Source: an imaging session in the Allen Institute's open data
# Layer 5 of visual cortex keeps seeing through two episodes that look like REM sleep

Forty-five minutes into an hour of watching drifting stripes, a mouse had sat still for over a minute when the output layer of its visual cortex came alive. Pyramidal cells and their dendrites roughly tripled their activity. The wheel under the animal began to quiver by fractions of a millimetre. A minute later the mouse jerked, and the cells settled. Fifteen minutes after the first episode began, the whole sequence happened again.

The episodes resemble rapid-eye-movement (REM) sleep, although no brain waves, muscle signals or video were available to confirm it. Whatever their name, they show that layer 5 has at least two ways of being highly active. Running and these motionless episodes raised cell-body activity by similar amounts, but they chose their cells almost independently and treated the dendrites differently. Through both, the cells went on reporting what was on the screen.

## The cells and the experiment

Layer 5 pyramidal neurons carry the results of cortical processing to other cortical areas, the striatum, the thalamus and the brainstem. Each sends an apical dendrite, the trunk, towards the brain surface, where its branches collect feedback from other regions. Spikes travel backwards up the trunk, and bursts of spikes can bring large amounts of calcium into it. The trunk is thus the link between a cell's output and its most distant inputs.

In this 109-day-old female mouse, the Rbp4-Cre line placed the calcium indicator GCaMP6f in layer 5 neurons. Two-photon imaging followed eight stacked planes of primary visual cortex about 9.5 times a second. Their nominal depths, 250 to 421 µm, are shallow for layer 5, so the cells' identity rests on the genetic line. The lower six planes held 232 active cell bodies, after removing cells seen twice. The top two cut through 64 active trunks. Activity is counted here in calcium transients, brief flashes that probably mark bursts and miss most single spikes.

The head-fixed mouse had no task. Gratings drifted in eight directions for two seconds each, with one-second grey gaps. Alternating blocks varied the contrast from 5 to 80% or the drift rate from 1 to 15 Hz. Six minutes of grey screen divided the session in half. The mouse ran for only 135 seconds, at about 4 cm/s. "Rest" below means time away from both running and the episodes, and may include drowsiness or non-REM sleep.

The basic visual responses were conventional. They began within about 0.2 seconds of the grating, and 164 cell bodies (71%) distinguished among directions, with all eight about equally favoured. Single cells were unreliable: the median tuned cell gave a detectable transient on 15% of strong, slow gratings in its best direction. Together, however, the cells identified the direction on 86% of held-out trials at high contrast and 1 Hz, and on 32% even at 5% contrast, where chance is 12.5%.

## Twice, layer 5 surged while the mouse stayed in place

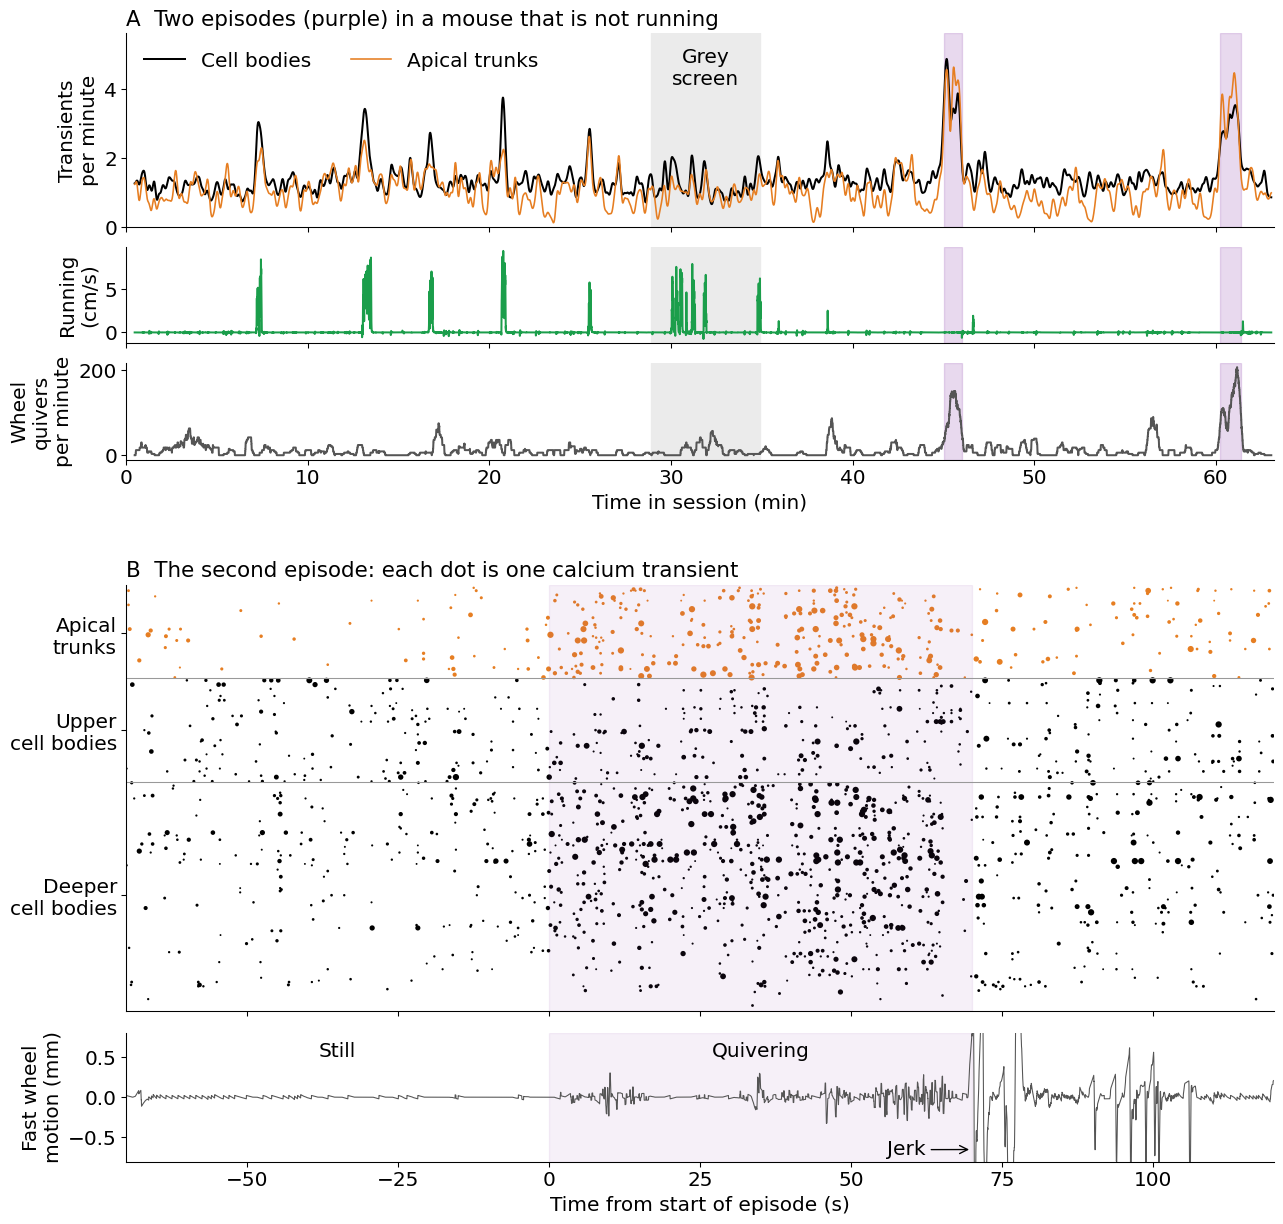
The episodes (purple in the figure, with borders judged by eye) began at minutes 45 and 60 and lasted about 60 and 70 seconds. Cell bodies went from 1.3 transients per minute at rest to 3.7 in the first episode and 3.0 in the second. Trunks went from 1.0 to 3.9 and 3.4. No other full minute exceeded 2.4 in cell bodies or 1.9 in trunks, although short running bouts briefly drove the cell bodies about as high. The transients also grew, from a median brightening of 63% to 87%, while staying brief, at about 0.4 seconds against 0.35 at rest.

The wheel marks the same two periods. Before them, the mouse had made no sizeable movement for 75 and 123 seconds. During them, the wheel stayed within a one-millimetre range but reversed direction about 120 times a minute, against 11 at rest. Each episode ended with an abrupt movement, and activity fell back within seconds. Quivering alone did not bring on the surge: during weaker quivering at other times, cell bodies produced only 1.4 transients per minute.

A seizure is an unlikely explanation, although some mice carrying this indicator gene do have epileptiform events (Steinmetz et al., 2017, PMC5604087). The cells did not fire in unison. No more than about 10% produced a transient in any half second, and the mean correlation between cells was 0.014, against 0.013 at rest. Nor did the surge come from the glow of surrounding tissue, whose mean stayed within about 1% of its level in the preceding minute. That background instead dipped at times by as much as 12%.

Other work makes REM sleep the best candidate. Head-fixed mice often fall asleep during imaging and can do so with their eyes open. Their cortical blood volume then rises greatly (Turner et al., 2020, PMC7758068), which could explain the dimming. In confirmed REM sleep, visual and neighbouring areas become especially active (Wang et al., 2022, PMC9653484), and the apical branches of layer 5 cells in the visual cortex of young mice produce many more calcium spikes (Zhou et al., 2020, PMC7511313). Stillness, then twitching, then a sudden awakening is the expected order of events. The likely driver is the chemistry of that state, high acetylcholine with little noradrenaline, but neither was measured.

## The episodes favoured the deeper cells

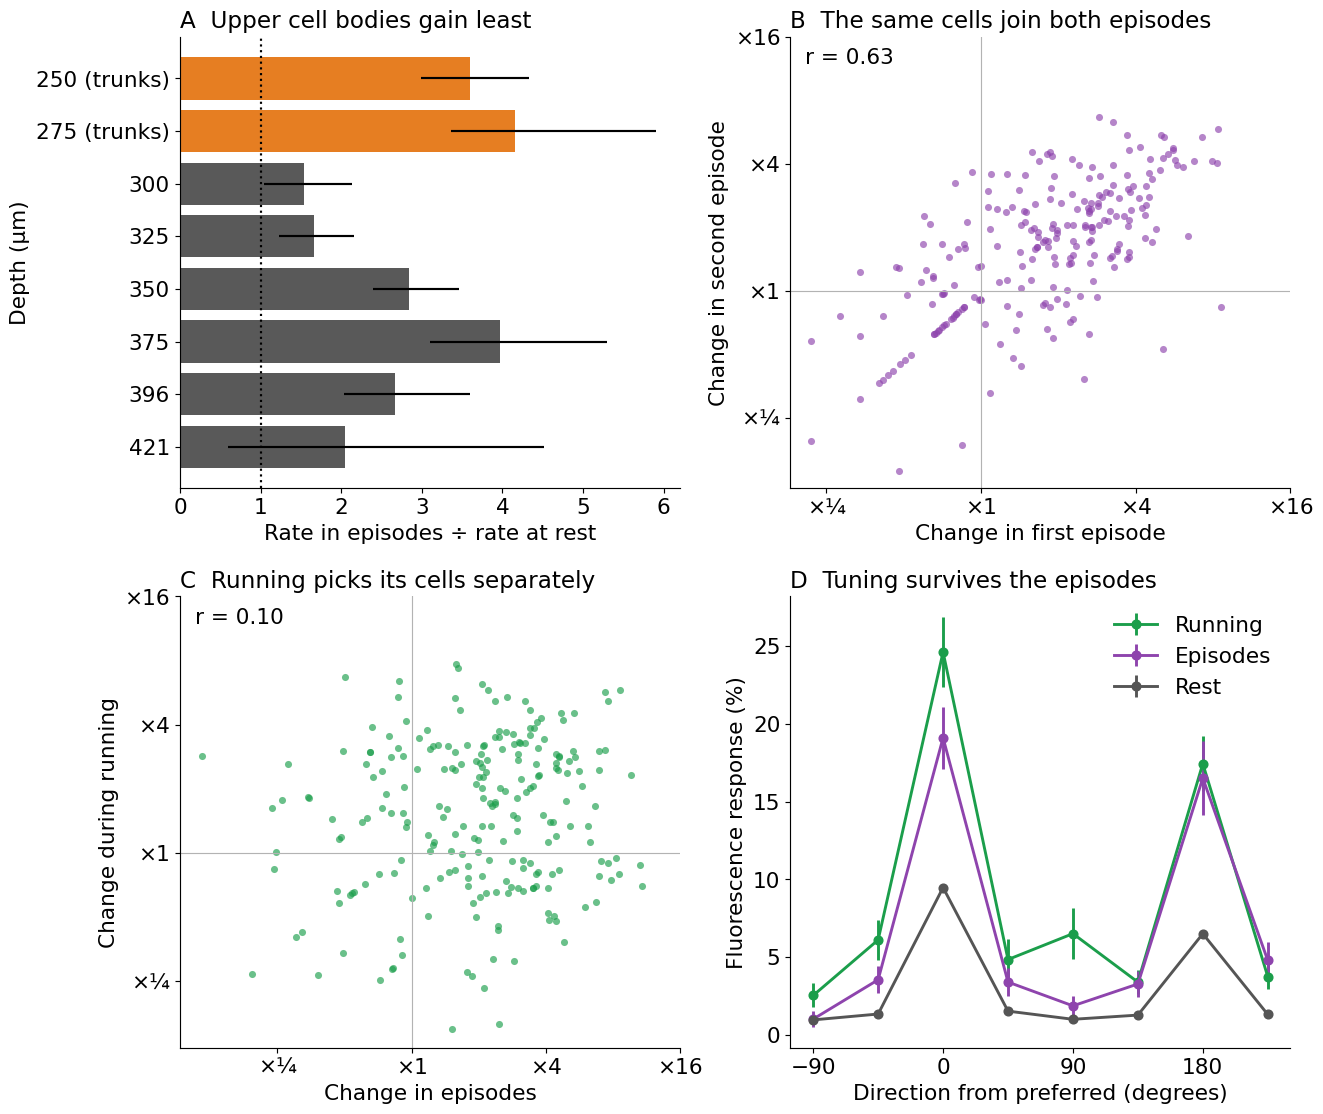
The surge was selective (panel A). The 73 upper cell bodies, at 300 to 325 µm, raised their rate 1.6-fold. The 159 deeper ones raised it 3.2-fold. Only 23% of upper cells increased significantly, against 55% of deeper cells and 67% of trunks. The typical upper cell barely changed, and 44% of them fell below their resting rate, against 15% of deeper cells, though most fired too rarely to prove a decrease. Among the cells with the clearest signals both increases were smaller, but the difference remained, at 1.5-fold against 2.4-fold.

Cells also tended to keep their roles. A cell's change in the first episode predicted its change in the second with a rank correlation of 0.63 (panel B), even though the first fell among gratings of varying contrast and the second among gratings of varying speed.

The deeper cell bodies were larger, with a median outline of about 270 µm² against 200 µm². Layer 5 is known to have an upper tier rich in slender cells that project within the forebrain, and a lower tier that includes large, burst-prone cells projecting to the brainstem. A reasonable guess is that the episodes mainly release the second kind. Projection targets were not identified here, and deep outlines are blurrier, so depth and size are only hints. Selectivity by cell class would not be surprising: layer 2/3 pyramidal cells in sensorimotor cortex become less active in REM sleep (Niethard et al., 2021, PMC8143210).

## Running chose its cells almost independently

Running during gratings raised cell bodies from 1.3 to 3.1 transients per minute, almost the level of the episodes. The increase was concentrated. Sixty-nine cells (30%) rose significantly and supplied 85% of the net gain. On the grey screen, where the mouse also ran a little more slowly, the rise was smaller, from 1.0 to 1.7.

A cell's response to running was repeatable between earlier and later bouts, with a correlation of 0.48. Yet it said almost nothing about that cell's response to the episodes, with a correlation of 0.10 (panel C). Of the 105 cells recruited by the episodes and the 69 recruited by running, 35 belonged to both groups. Chance would give 31.

Nearly all the running came before the episodes, so a slowly changing population could imitate this result. But the cells' resting rates were stable between the two halves of the session (correlation 0.83), and comparing each state with its own half left the answer unchanged (0.08).

A single excitability dial, turned up in both states, would have lifted the same cells. The two states more probably act through different inputs or receptors, unevenly distributed among neighbouring neurons.

## The cells kept seeing during the episodes

If the episodes were sleep, the cortex might be expected to lose touch with the screen. It did not (panel D). Tuned cells kept their preferred orientations, and the difference between their responses to the preferred and the perpendicular orientation grew 2.1-fold (95% interval 1.7 to 2.5) relative to matched gratings at rest. Running enlarged it 2.6-fold.

Activity that needed no grating grew too. In the grey gaps, deeper cells went from 0.8 to 2.8 transients per minute. With both signal and background raised, the message was nearly as readable as before. A readout trained only on resting trials named the correct direction for 26 of the 35 gratings of at least 20% contrast shown during the episodes. That is 74%, against 80% for matched gratings at rest. It named the correct orientation for 94%. During running it got 19 of 21 directions right.

The eye facing the screen must therefore have been at least partly open, and the thalamus was passing on patterned input. Preserved tuning also shows that the same cells stayed in focus. This is the result that most strains the sleep reading, since an unusual waking state would produce it too. It does not rule sleep out: neurons in the human temporal lobe keep selective responses to sound during REM sleep (Hayat et al., 2022, PMC9276533). If this mouse was asleep, any disconnection from the visual world probably arose beyond, or alongside, these output cells.

## Running weakened the trunk's signal relative to the cell body's, and the episodes did not

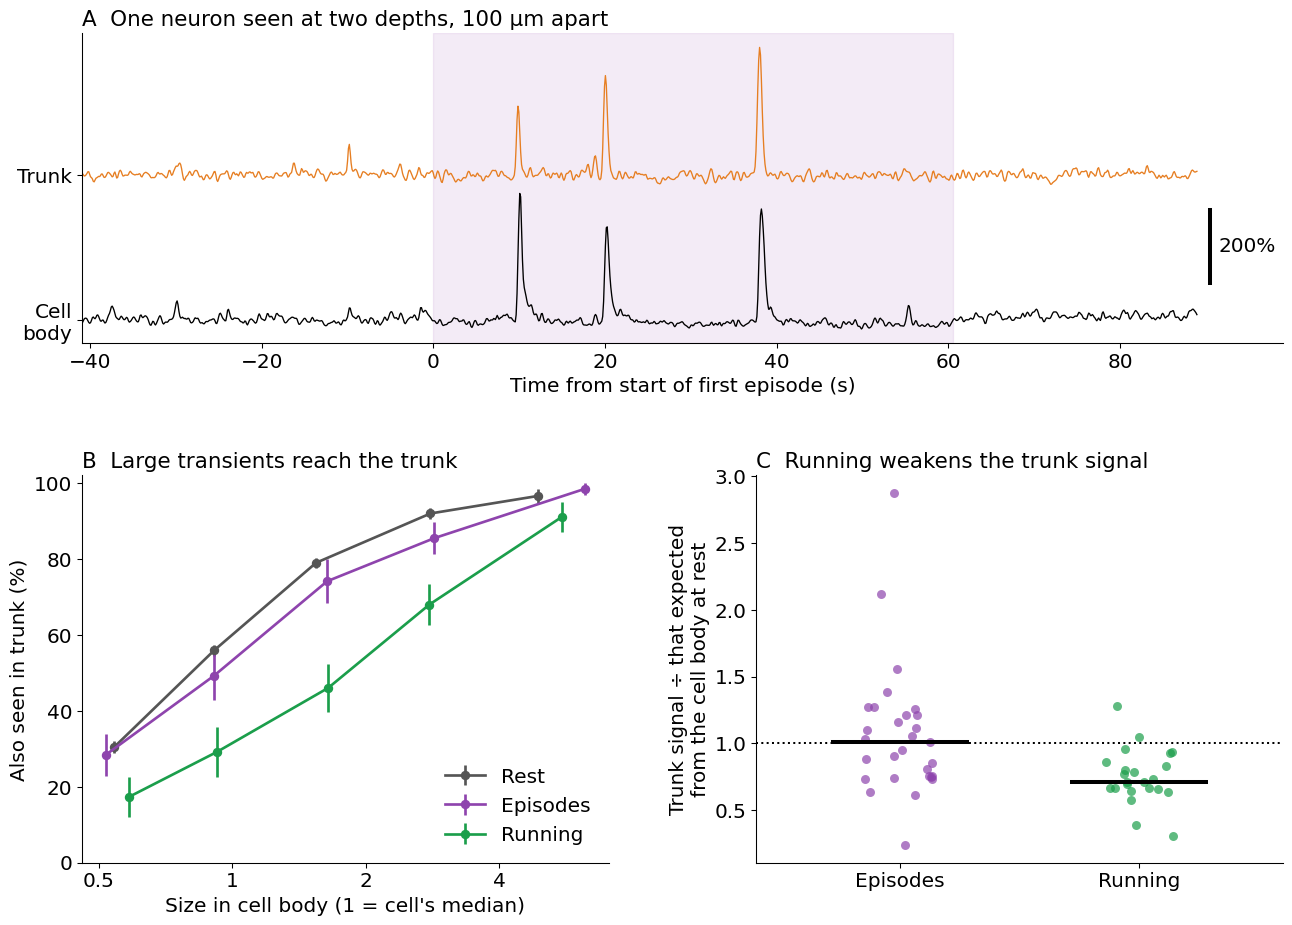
For 29 neurons, a trunk could be matched to its cell body by shared activity and by the common slant of the dendrites. The two sites lay a median of 112 µm apart. At rest, 85% of trunk transients came with a signal in the cell body, against 11% by chance. Only 60% of cell-body transients were visible in the trunk, ranging from 30% of the smallest to 97% of the largest (panel B). Matching by activity favours well-coupled cells, and small trunk signals are easily missed. Even so, the asymmetry agrees with earlier work, in which weak firing fades along the dendrite and strong firing invades it (Francioni et al., 2019, PMC6974354).

The episodes left this relationship intact. For a given transient in the cell body, the trunk signal was 1.01 times its resting size (panel C), and 82% of trunk transients still had a partner below. So the trunks were not mainly firing on their own. Their surge largely reflected more frequent and larger events in the whole neuron. The fine branches near the surface were out of view and could have behaved differently.

Running did change the relationship. Trunks produced about twice as many transients as at rest, but for a given transient in the cell body their signal fell to a median of 0.71 of its expected size (95% interval 0.66 to 0.80). It was lower in 21 of the 23 neurons with enough transients. The weakening appeared in each of the five main running bouts during gratings. It was gone in the 15 seconds after the mouse stopped, when the ratio was 1.04.

Movement of the brain is the obvious rival, because a thin dendrite easily slips out of focus. But the trunks' brightness between transients held steady during running, at 1.03 times its resting value. Cell bodies seen in two planes showed no comparable mismatch. The weakening also held for isolated transients, at 0.77.

One possible cause is inhibition from somatostatin interneurons, which target dendrites. In more superficial layers, running activates these cells during visual stimulation but hardly in darkness (Pakan et al., 2016, PMC5030095). The ratio here was 0.66 when the mouse ran with gratings and 0.83 on grey, though grey is not darkness and only seven neurons contributed to the second figure. Alternatively, running may spread spikes out in time, so that they fill the cell body with calcium but invade the trunk less well. Cell-body transients were indeed about a quarter broader during running, but allowing for their shape still left a ratio of 0.80. The finding needs repeating, because Francioni and colleagues found no effect of running on coupling.

## The end of a fast grating set off a rebound in a small group of cells

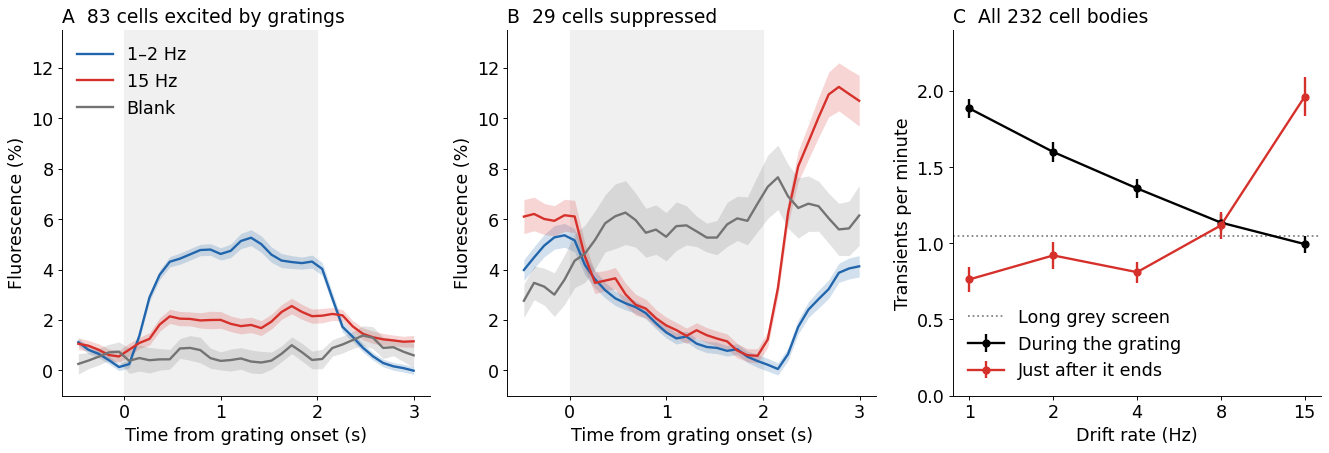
Averaged over directions and compared with the gap just before, high-contrast gratings excited 83 cell bodies (36%) and suppressed 29 (13%). Compared with longer stretches of grey, the counts were nearer 50 and 20. The 29 suppressed cells were commonest near the top of the layer, making up 23% of upper cells and 8% of deeper ones. They produced 2.4 transients per minute on blank trials, 1.6 at just 5% contrast and 0.7 at 80%.

What followed a grating depended on its speed (panel C). At 1 Hz, the population averaged 1.9 transients per minute during the grating and 0.8 in the gap after it, below the grey-screen rate. At 15 Hz the order reversed, with 1.0 during and 2.0 after. This held in both halves of the session. Fifty-three cells were significantly more active after 15 Hz than after slow gratings, and six were less active.

The reversal came mostly from the suppressed cells, which reached 8.0 transients per minute after 15 Hz, three times their grey-screen rate (panel B). Just ten cells supplied about 60% of the population's rise, while cells outside the suppressed group averaged about 1.1 both during and after the grating. A smaller set of suppressed cells, identified from separate trials, also overshot, by about twofold. Slow gratings silenced these cells about as deeply but produced no comparable overshoot, so the depth of suppression cannot by itself explain the rebound.

A plausible mechanism is that slow gratings drive the circuit hard and leave it adapted, whereas fast ones recruit inhibition with little excitation. When that inhibition lifts, unadapted cells are free to fire. An offset signal inherited from the retina or thalamus would also fit.

## A blank screen changed which cells were active more than how much

On the long grey screen, resting cell bodies produced 1.05 transients per minute, only 17% fewer than the 1.27 of the grating blocks. The small difference hid an exchange. Grating-excited cells fell from 1.6 to 0.75, suppressed cells rose from 1.6 to 2.5, and the rest stayed near 0.9. The switch to grey caused no sustained population surge: the rate was 1.3 in the first ten seconds, against 1.2 in the minute before.

Spontaneous activity carried a faint imprint of the visual circuit. Pairs of cells that fluctuated together on grey tended to share trial-to-trial fluctuations during gratings (correlation across pairs 0.18) and, more weakly, to like the same gratings (0.09). Both values exceeded shuffled controls. Shared inputs or connections among similarly tuned cells probably leave this trace, but it accounts for little of what the cells did with nothing to see.

## What one session can support

These results come from one mouse, two episodes and just over two minutes of running. The many cells make the contrasts within this animal clear, but they cannot show how common such episodes are. REM sleep, the identity of the deeper cells and dendritic inhibition all remain interpretations. Brain-wave and muscle recordings would settle the first.

What was measured is that a motionless animal's layer 5 can be as active as a running animal's, with a different selection of cells, stronger calcium signals in its trunks for the same signal in its cell bodies, and a largely intact report of the gratings on the screen. A stationary wheel concealed at least two very different states of this circuit.

